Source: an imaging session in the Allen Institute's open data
# Cells that fire after the picture has gone: layer 2/3 of visual cortex in a mouse that works, then quits

In this patch of primary visual cortex, about half of the neurons driven by a familiar picture do most of their firing after it has left the screen. Some give a brief burst as it vanishes. Others wait roughly a quarter of a second longer, fire into the blank screen, and stop when the next picture arrives. These late cells are choosy about which picture came before, so the cortex keeps a rough record of a picture while there is nothing to see.

The mouse added an experiment of its own. Halfway through the hour it all but stopped doing its task, and then alternated between running and sitting still while the same pictures kept coming. The cells kept their preferences and their order of firing. The size and shape of their responses changed a great deal.

## The circuit and the experiment

Excitatory neurons in layer 2/3 of primary visual cortex combine visual input from layer 4 with input from their neighbours, from inhibitory cells and from other cortical areas. They send the result on to higher visual areas. Here 167 of them were imaged 175 µm below the surface, 31 times a second, in one adult male mouse from the Allen Institute's Visual Behavior project. The cells made GCaMP6f, a protein that brightens with the calcium admitted by spikes. Below, "activity" means that signal with its slow decay discounted, and with the glow of the surrounding axons and dendrites, the neuropil, subtracted.

One of eight natural pictures flashed for 250 ms, followed by 500 ms of grey. It repeated, typically a dozen times, and then changed. A lick after a change earned water. About 3% of flashes were omitted. The mouse knew these pictures from 12 earlier sessions. Five minutes of grey screen preceded and followed the task, and a short film shown ten times ended the session.

For the first 30 minutes the mouse caught 78 of 102 changes (76%). It was an impulsive worker, also licking at 19% of comparable unchanged flashes and at 7 of the 13 formal no-change tests. In the last 30 minutes it caught 6 of 168 changes. I call these halves "working" and "after quitting".

## 1. A few cells answer each picture, at three different times

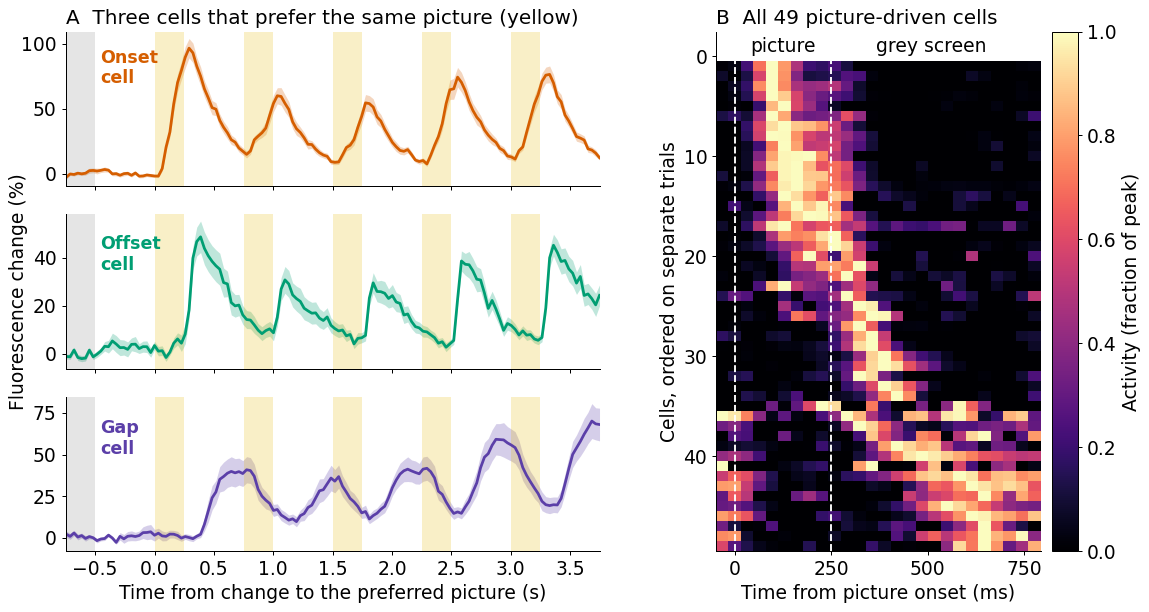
Forty-nine of the 167 cells (29%) were clearly picture-driven, meaning that one picture reliably raised their fluorescence at least 2% above its level for a typical picture. About 30 exceeded 5%. Each picture was the favourite of only 3 to 11 cells. Even so, the population identified the picture on 90% of held-out flashes, where guessing gives 12.5%. Such sparse coding is the standard result for these cells (Garrett and colleagues, eLife, 2020).

Their responses covered the whole 750 ms cycle. Panel A shows three cells that prefer the same picture, and panel B shows all 49. Twenty-three **onset cells** fired during the picture, reaching half their peak a median of 78 ms after it appeared. Thirteen **offset cells** reached half peak at about 300 ms, just after it disappeared. Thirteen **gap cells** did so at about 500 ms, when the screen had been grey for a quarter of a second. The borders are my own cuts through a fairly continuous spread, but 48 of the 49 cells fell in the same group on two separate sets of trials.

Onset cells were the most selective. Their second-best picture drew a median of 8% of the response to their best, against about a third in the later groups, or a fifth among the strongest late cells. The likely reason for such sparseness is that strong local inhibition lets a cell cross threshold only when a picture closely fits its inputs. Offset cells probably respond to the return to grey, which is itself a patterned change in brightness, though the flash length was never varied to test this.

The other cells were mostly quiet, with a median of one large calcium transient every three minutes, but many could see perfectly well. The film reliably drove 22% of them, compared with 18% of the picture-driven cells. Twelve of the 13 most reliable film cells had no clear picture response. Eight pictures evidently sample only a little of what this tissue can represent.

## 2. Gap cells report which picture has just gone

Gap activity is new activity, and cannot be the fading glow of an earlier response. In 12 of the 13 gap cells, fluorescence climbed during the grey interval, by as much as 30%, while the surrounding neuropil changed by 1% or less. Five gap cells were strong, with average responses of 15–49%. The other eight were modest, at 2–7%, so the strong five dominate the group averages.

Between them the gap cells preferred six of the eight pictures. Their activity in the last 300 ms or so of grey identified the preceding picture on 39% of held-out flashes, against 13% with shuffled labels. The strong five alone did almost as well. Movement does not account for this. When the mouse was sitting still and not licking, all 13 were more active after their own picture than after others, by more than sixfold overall. A single showing was enough to set them off. Because 94% of flashes were repeats, the picture just gone was also the one to expect next, so this task cannot cleanly separate a trace from a prediction.

Two features hint at the mechanism. First, gap cells were active on a plain grey screen outside the task, with a median of 1.5 transients per minute against 0.2 for onset cells (p = 0.003). Second, their average activity fell to zero when the next picture arrived, whether it was the same picture or a new one.

My guess is that these are excitable cells which pictures hold down, and which rebound most strongly after one particular picture. A negative afterimage inherited from the retina or thalamus would look much the same, and this recording cannot tell the two apart. Late firing need not mark a fixed cell type, since two gap cells also responded promptly, and nearly as strongly, to a different picture.

There is a partial precedent. Funayama and colleagues (PLoS Biology, 2015) found that a very brief grating evokes a second, orientation-selective depolarisation in mouse layer 2/3, from about 0.4 to 2 s later. They saw no clear late wave with flashes longer than 200 ms, however, so gap firing may have a different origin. In the present task, activity that builds between familiar pictures has been described as typical of VIP inhibitory cells and rare in excitatory cells (Garrett and colleagues, 2020). Here a picture-specific form appears in 8% of all the cells, and in a quarter of the picture-driven ones.

## 3. Repetition weakens the early response and spares the late ones

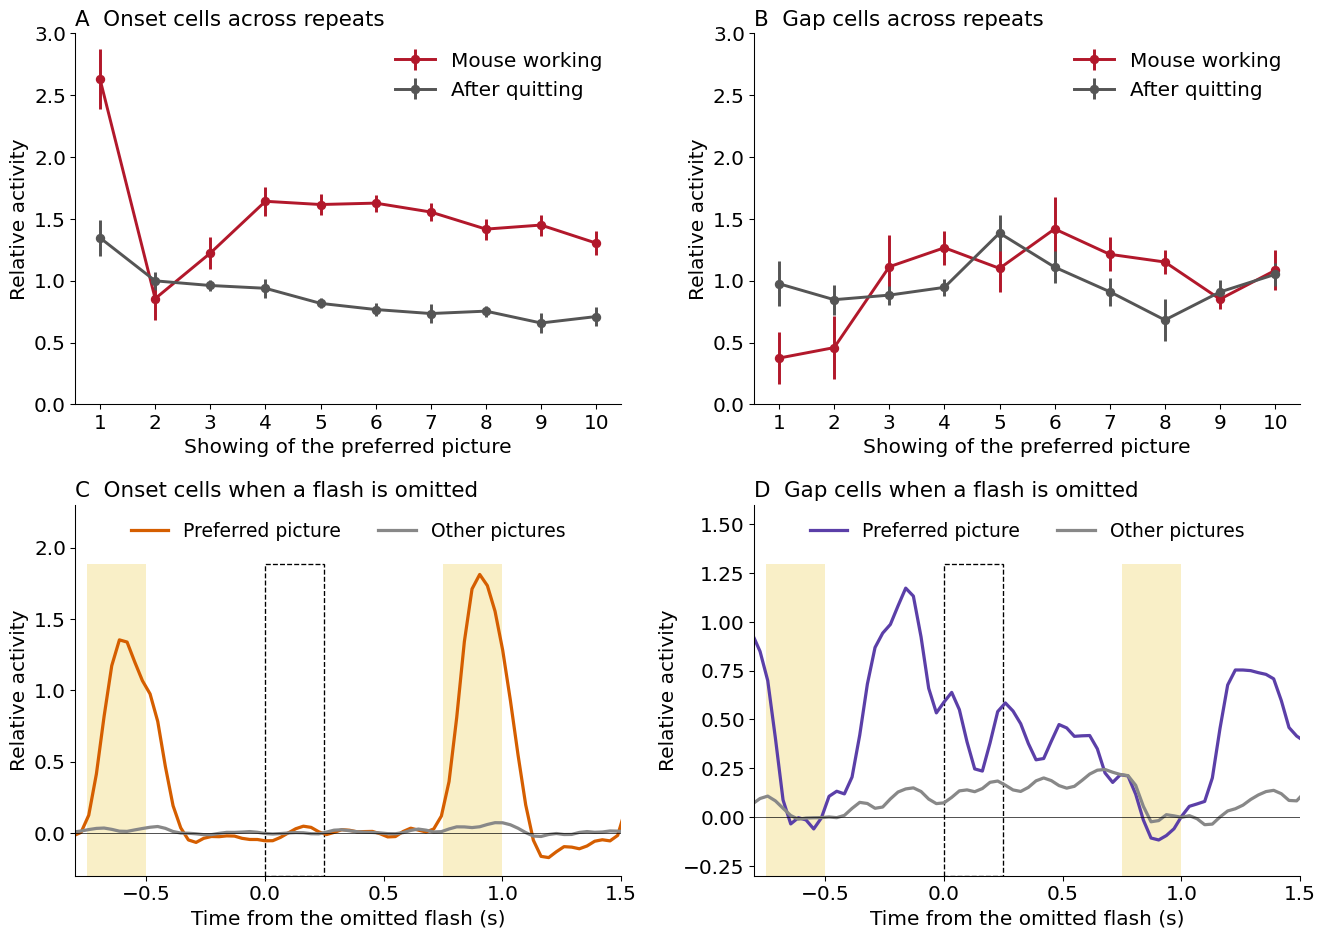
All 23 onset cells responded more to a newly changed picture than to its later repeats. By the sixth to tenth showing their pooled response was 55% of the first. This proportion was almost the same while the mouse worked (56%) and after it quit (54%), so the adaptation needs neither reward nor effort. It also recovered quickly: one omitted flash made the next response 46% larger. Depression of recently used synapses is the likely cause, and modelling suggests that adaptation of this kind can supply the memory the task requires (Hu and colleagues, PLoS Computational Biology, 2021).

The later cells behaved differently. Offset cells kept 93% of their first response. Gap cells reached 134%, although that rise was not significant over the whole session. Repetition therefore tilts the representation of a picture toward the interval after it, mainly because the early response shrinks. An omission, which refreshed the onset cells, weakened the next response in 12 of the 13 gap cells, to 60% of normal overall. The reason for this is unclear.

The task left its own mark on both groups. While the mouse worked, gap responses started low after a change and then roughly tripled, rising in 11 of 13 cells (p = 0.003). After it quit they stayed flat, close to that later level (panel B). This looks more like a brief suppression than a build-up, and it also followed the few missed changes. Onset cells dipped on the second showing (panel A), but only after caught changes, when the mouse had stopped running to drink. They then gave about 40% of their later response, against 135% after a miss.

## 4. The trace fades within about a second

Omitted flashes stretched the grey interval to 1.25 s and showed how long the trace lasts (panels C and D above, where the dashed box marks the missing flash). Onset and offset cells gave no picture-specific response at the time their picture was due. They did not fill in the missing image.

Gap cells kept firing at about 40% of their earlier level. Between 0.6 and 1.3 s after their picture had vanished, they were about twice as active as after other pictures (p < 0.01 against shuffled labels). The two curves met by the end of the interval, and a readout of single omissions identified the picture less than a fifth of the time, little better than chance. This looks like a passive after-effect running down, with no second burst at the expected time. Electrical recordings in the same task likewise found no distinct omission response in visual cortex, only a continuing ramp (Nitzan and Buzsáki, Science Advances, 2025).

The trace lasts long enough to bridge the normal gap, but nothing here shows that the mouse uses it. Gap activity just before a change was about the same whether the mouse went on to catch the change or miss it.

## 5. The response to a change shrinks after quitting, even during running

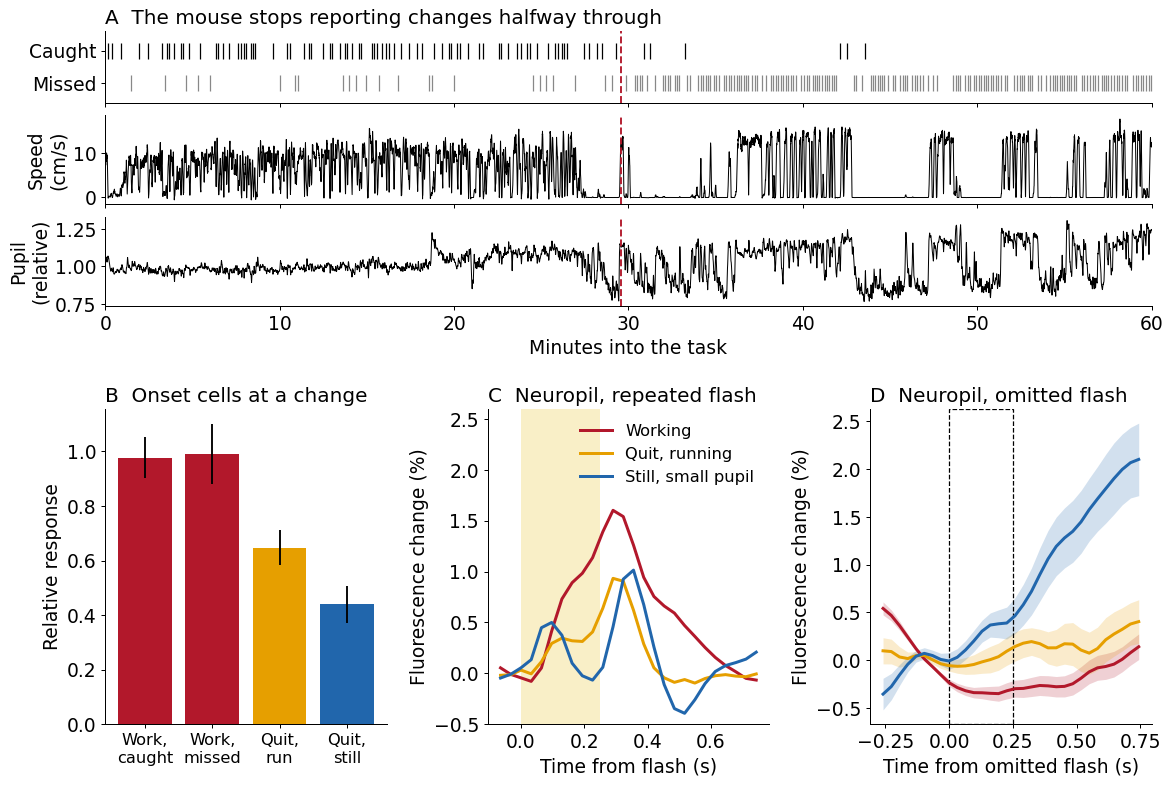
Running and arousal are known to strengthen visual responses in mice. This session partly separates them from doing the task, because after quitting the mouse often ran faster than it had while working (12 against 9 cm/s), with a pupil 15% wider.

Onset cells nevertheless gave only 65% of their working response to a change during those later runs, and 44% when the mouse sat still (panel B). The response fell in 16 and 20 of the 23 cells, respectively. The drop was already present in the first 220 ms, well ahead of the typical lick at 480 ms. Responses to repeated pictures fell in the same direction, to 78% and 53%, though only the second drop was significant.

The size of the response did not predict success on individual trials. Within the working half, the 78 caught and 24 missed changes evoked similar responses (0.98 and 0.99 on the same scale). The picture also stayed legible after quitting. The population identified it on 94% of flashes during working runs, 97% during later runs and 83% during rest. This patch of cortex was still supplying good information when the mouse stopped acting on it.

A sustained, task-related input, perhaps cholinergic or from frontal cortex, could add gain beyond that of running. But the mouse quit only once, so engagement cannot be separated from satiety or slow habituation, and elapsed time explains the drop about equally well. Gaze matters too. In 13 of the 23 onset cells the response rose or fell with horizontal eye position, and the eye sat in a different place after quitting. At matched eye positions, on few trials, the later runs gave about 80% of the working response.

The imaged field also crept 16 µm sideways and brightened by about 10%, mostly in the first half. A general loss of signal is unlikely, however, because the cells' largest transients were as big late as early, and offset and gap responses held up during the later runs.

## 6. Rest splits the response in two and lets the blank screen fill with activity

Stillness did more than turn the volume down. When the mouse sat with a small pupil, onset cells kept 62% of the earliest part of their working response to a repeated picture, up to 115 ms, but only 31% of the remainder. They fell almost silent between 140 and 220 ms, then fired again as the picture ended. The neuropil, which pools many local fibres, showed the same thing (panel C above). Its single broad wave split into two pulses, at about 100 and 350 ms, with a trough while the picture was still on.

Omissions exposed the reverse effect (panel D). In the working mouse the neuropil stayed low through the long blank, with a net change of 0.03% across 64 omissions. In the resting mouse with a small pupil it climbed by 1.8%, rising on 22 of 25 omissions, without running or a shift of the image. Among cell bodies the rise at rest came mostly from gap cells, which brightened by 2.6% while the rest averaged almost nothing.

A plausible reading is that at rest each flash triggers a brief excitation followed by strong suppression, and that skipping a flash releases the network. The two pulses resemble the roughly 5 Hz rhythm reported for familiar stimuli (Gao and colleagues, Journal of Neuroscience, 2021). They are 250 ms apart, however, exactly the length of a flash, so they may simply be responses to its start and end.

Cells also differed in which state suited them. After quitting, 18 of the 49 responded clearly more during running, but five responded clearly more during rest, where chance would give about one. One strong gap cell was eight times more active at rest, and the difference remained at matched eye positions. State, together with the shifts of gaze that accompany it, therefore helps to select which cells carry a picture.

## 7. Cells keep their roles, but are only loosely coupled

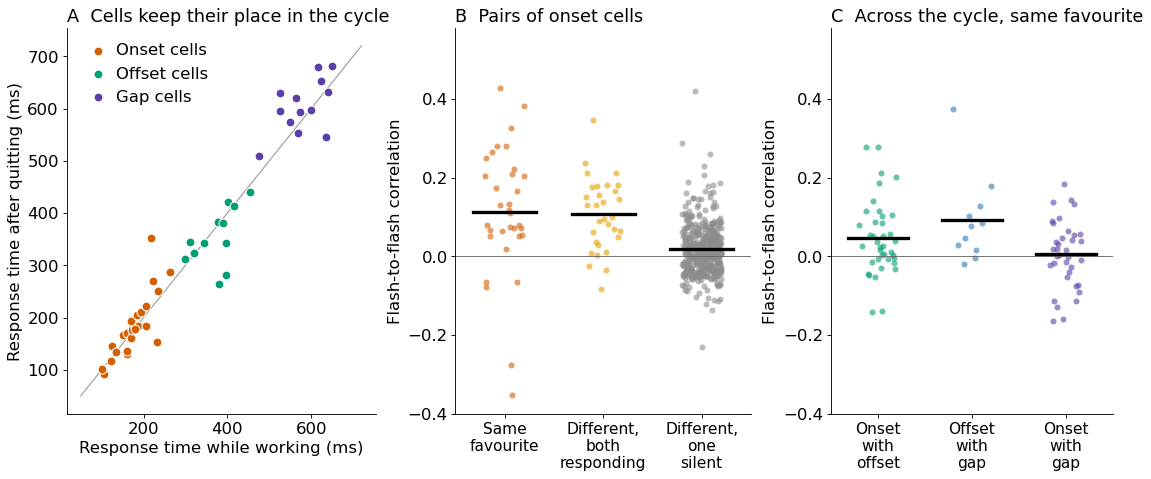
Through all this, 44 of the 49 cells, including nearly every onset cell, preferred the same picture in both halves of the session. Interleaved sets of trials gave much the same count, so there was no measurable drift in preference. Timing was just as firm (panel A). The centre of each cell's response moved by a median of 18 ms between halves, within a spread of more than 500 ms across cells (correlation 0.97). What a cell answers to, and when, is probably set by its wiring, with state adjusting the strength.

Onset cells that shared a favourite picture also tended to share their good and bad flashes (panel B). Their responses to that picture correlated at 0.11 on average, positively in 28 of 33 pairs, after allowing for running, pupil, gaze, licking, image motion and time. But a common favourite was not required. Cells with different favourites correlated about as well on pictures that drove them both, and fell to 0.02 when one of the pair was nearly silent. About half of the correlation went with flash-to-flash swings in the neuropil of the whole field.

Similarly tuned neurons are known to connect to one another (Ding and colleagues, Nature, 2025), but a fluctuating drive common to all active cells would be enough to explain these numbers. Like-minded onset cells did lie somewhat closer together than chance, about 130 against 170 µm, though this came from one cluster of six cells.

The coupling faded across the cycle (panel C). For the same picture, onset cells correlated at 0.05 with offset cells, and offset cells at 0.09 with gap cells, in just 11 pairs. Onset and gap cells were essentially uncorrelated, so a strong onset response said almost nothing about the gap response that followed. The orderly progression in the first figure could be a loose relay or a set of parallel responses with different delays. Correlations this weak cannot decide between them.

## What this session adds

In this one field of one mouse, a familiar picture leaves two different marks. Onset cells become less responsive to it, which makes a change stand out. A smaller, largely independent group fires after it, resists adaptation, and carries a fading trace of its identity for about a second. Both keep their tuning when the animal gives up the task. Whether the late activity arises in cortex, whether it depends on training, and whether any downstream area reads it remain open questions.

